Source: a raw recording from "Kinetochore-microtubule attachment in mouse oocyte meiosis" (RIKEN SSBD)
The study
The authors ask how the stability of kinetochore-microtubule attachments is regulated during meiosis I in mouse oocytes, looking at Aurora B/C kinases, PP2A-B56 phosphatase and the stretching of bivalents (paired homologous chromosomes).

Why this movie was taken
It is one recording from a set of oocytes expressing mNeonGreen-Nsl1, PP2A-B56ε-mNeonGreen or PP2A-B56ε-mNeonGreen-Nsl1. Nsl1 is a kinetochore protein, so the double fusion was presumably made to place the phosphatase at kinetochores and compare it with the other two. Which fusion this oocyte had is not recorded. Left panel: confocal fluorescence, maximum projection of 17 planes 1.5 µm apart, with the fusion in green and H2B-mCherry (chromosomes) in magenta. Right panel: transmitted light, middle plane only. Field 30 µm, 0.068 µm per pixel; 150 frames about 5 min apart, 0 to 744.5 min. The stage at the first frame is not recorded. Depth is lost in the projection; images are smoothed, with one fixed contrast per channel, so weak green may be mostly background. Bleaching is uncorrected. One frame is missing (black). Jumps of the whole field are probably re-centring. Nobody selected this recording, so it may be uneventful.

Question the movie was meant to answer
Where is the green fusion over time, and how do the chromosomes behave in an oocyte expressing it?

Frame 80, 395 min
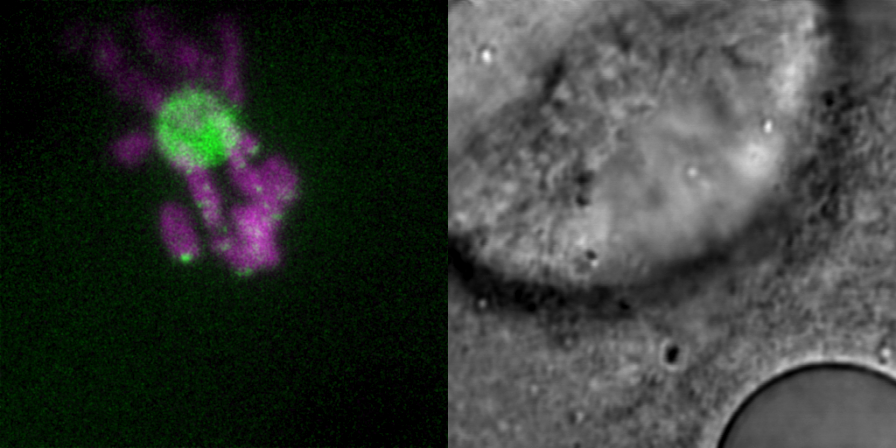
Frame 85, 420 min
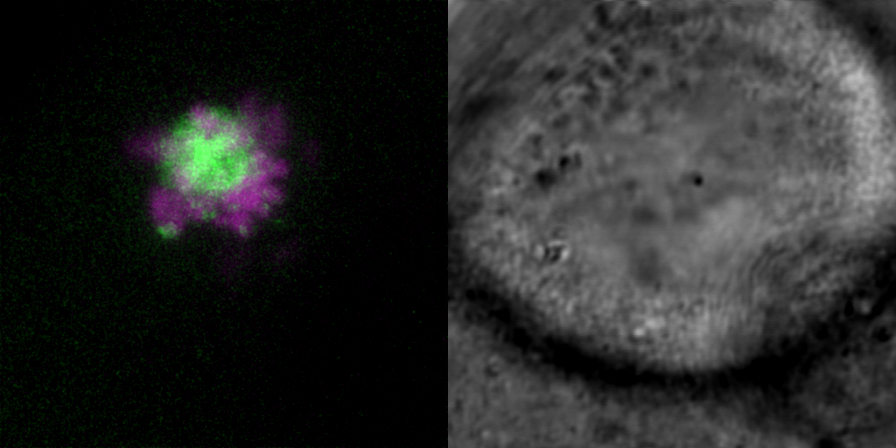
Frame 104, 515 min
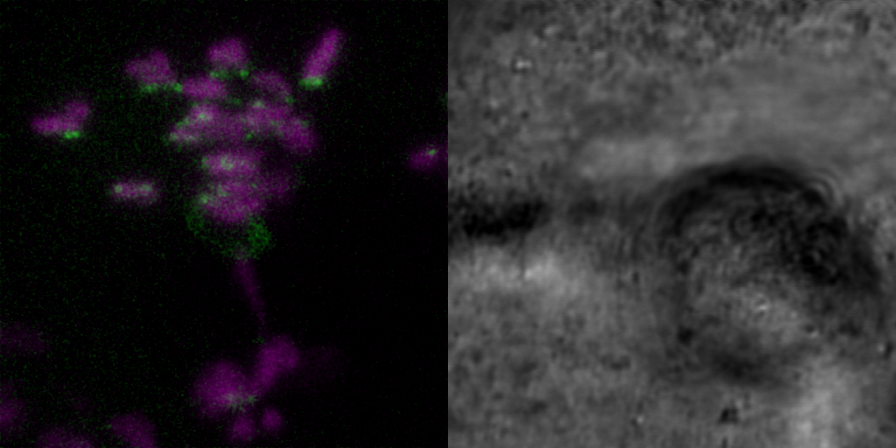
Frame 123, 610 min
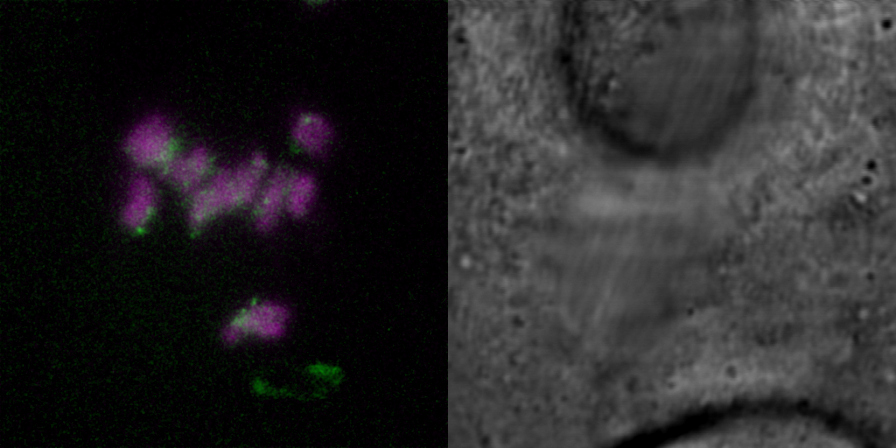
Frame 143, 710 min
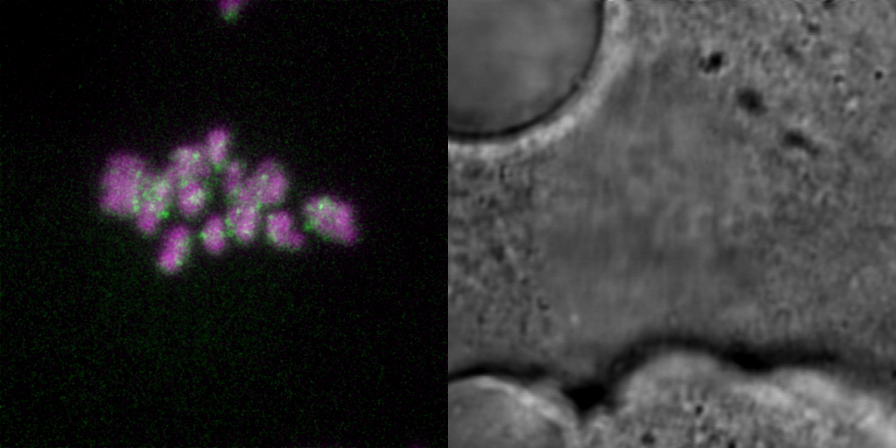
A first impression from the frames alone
A hollow fusion-bearing shell outlives the midbody core by over three hours. From 425 to 465 min the plate resolves into a shrinking dense core and a fainter hollow shell about 6 µm wide. The core vanishes, but the shell persists until it leaves view near 680 min. At 595 min it is a flattened ellipse, at 635 min an angular ring with thickened corners, and it lies near a membrane boundary. The two parts differ in lifetime, so the fusion probably binds two structures: core microtubules, and a ring or membrane-associated scaffold. A phosphatase-bearing scaffold lasting into meiosis II is not explained by the background. It may be an oversized midbody ring, a persistent intercellular bridge or a cortical patch.

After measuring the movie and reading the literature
Wide division ring appears to outlast its core
In one egg cell whose chromosomes crowded the cut site of its first division, the dense green midbody material vanished in 40 minutes while a hollow green ring about 6 micrometres wide was seen later, probably the same structure still there over three hours on.

A hollow green shell is present in 1 of 4 oocytes. That it outlives its core for over three hours is likely but was not tracked without breaks.

At anaphase I the fusion gathers as puncta across the midzone and packs into a disc about 6 um wide. From 425 min a dense core lies at one edge of a fainter hollow shell. The core shrinks from 15.8 to 0.1 um2 in 40 min in view, while kinetochore contrast does not fall, so bleaching is unlikely. The shell is a clear ring to about 485 min and a rim at 510-515. It is then undetected in most frames to 575 min, with small unresolved patches at 535-540 and 560-565. From 580 to 680 min a flattened ellipse, then a tilted ring, is seen, 6.1-6.2 um long at first, without red signal or fading. Similar size, hollow form and the patches suggest one object. All views are maximum projections, so a dome and a ring look alike and depth is unknown.

The simplest biology is a meiotic midbody. The nearest paper opened shows a core, ring and cap in mouse oocytes and a remnant persisting to metaphase II; B56 is also expected at the central spindle. A core lost with its microtubules and a ring that stays need no new scaffold (inference). The reported cap regresses in late telophase, so the late object fits ring or remnant better. Calling it phosphatase-bearing is unjustified: the construct is unrecorded.

Against this reading, no other movie shows a hollow shell (0 of 3). L6 has two compact bodies of 1-2 um in the gap beside the polar body, which could be aggregates. L12 shows midzone patches and then loses the site; L2 cannot be scored.

The ring's width may reflect cytokinesis around chromosomes. They lie against the midbody through telophase, and an H2B thread leaves the shell in two frames, 510-515 min. The same test finds no thread in eight late frames. Cause is therefore untested; chromatin-delayed abscission is known from somatic cells (abstracts only).

The source paper was unavailable; record and abstract do not mention this. I judge it a new case of a known structure, from one oocyte. MKLP1, tubulin and membrane markers, a dye test of continuity and a known construct would decide.

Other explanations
1) Aggregate of overexpressed fusion from the midzone: L6's compact lumps and the late ring's thick ends fit; a closed hollow outline of steady length fits less well. About 18%. 2) The late ellipse is another object, such as a cortical patch: tracking gaps allow it; faint patches bridging the gap, similar size and lack of H2B argue against. About 12%, overlapping with others. 3) One midbody seen at changing tilt in projection: explains the core's shift to the edge and the changing minor axis, but not a core area falling over 100-fold in 40 min. About 5%. 4) Bleaching: disfavoured, as kinetochore contrast did not fall. 5) Display, bleed-through or re-centring artefact for the shell: under 2%; no red, many frames. Projection could still turn a sheet or ring into an apparent shell, and a dome and a ring cannot be told apart.

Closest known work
Nearest, PMC10654508 (opened): mouse oocyte midbody with core, ring and MKLP1/RACGAP1 cap; cap resolves in late telophase, remnant stays between egg and polar body at metaphase II. Same: a ring or cap distinct from the microtubule core, persistence into MII. Different: no B56 or Nsl1 and no trapped chromatin in passages read; forced symmetric division abolished the cap. Left as new: this fusion in such a structure, its large width, chromatin at the site. PMC13689505 (opened in passages): review, ring-plus-cap and remnants; no B56/Nsl1 in passages read. PMC7108865 (opened in passages): cites KIF4A-PP2A-B56 at the anaphase central spindle, somatic. PMC7072534 (opened in passages): B56 in oocyte meiosis I, no midbody passage found. PMC7760350 (abstract only): ascidian polar-body midbody remnant. PMC4855533, PMC8699595 (abstracts only): chromatin in the bridge delays abscission in somatic cells.

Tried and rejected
Ring fit before frame 91 and masks at frames 117 and 122 failed and were not used. Early disc brightness was not used, because of saturation and merging kinetochores. A ring-aligned red average gave no thread (centre 2.82, flank 2.63); it had no positive control, so row profiles that find the thread in frames 103-104 were rerun on eight late frames, again with none found. Gap search outside chromatin found patches in some frames, nothing in place in most. L2 as a negative failed: site out of field. Cortical position is unproved, as transmitted light is one plane. A Nsl1 midbody search could not be run.

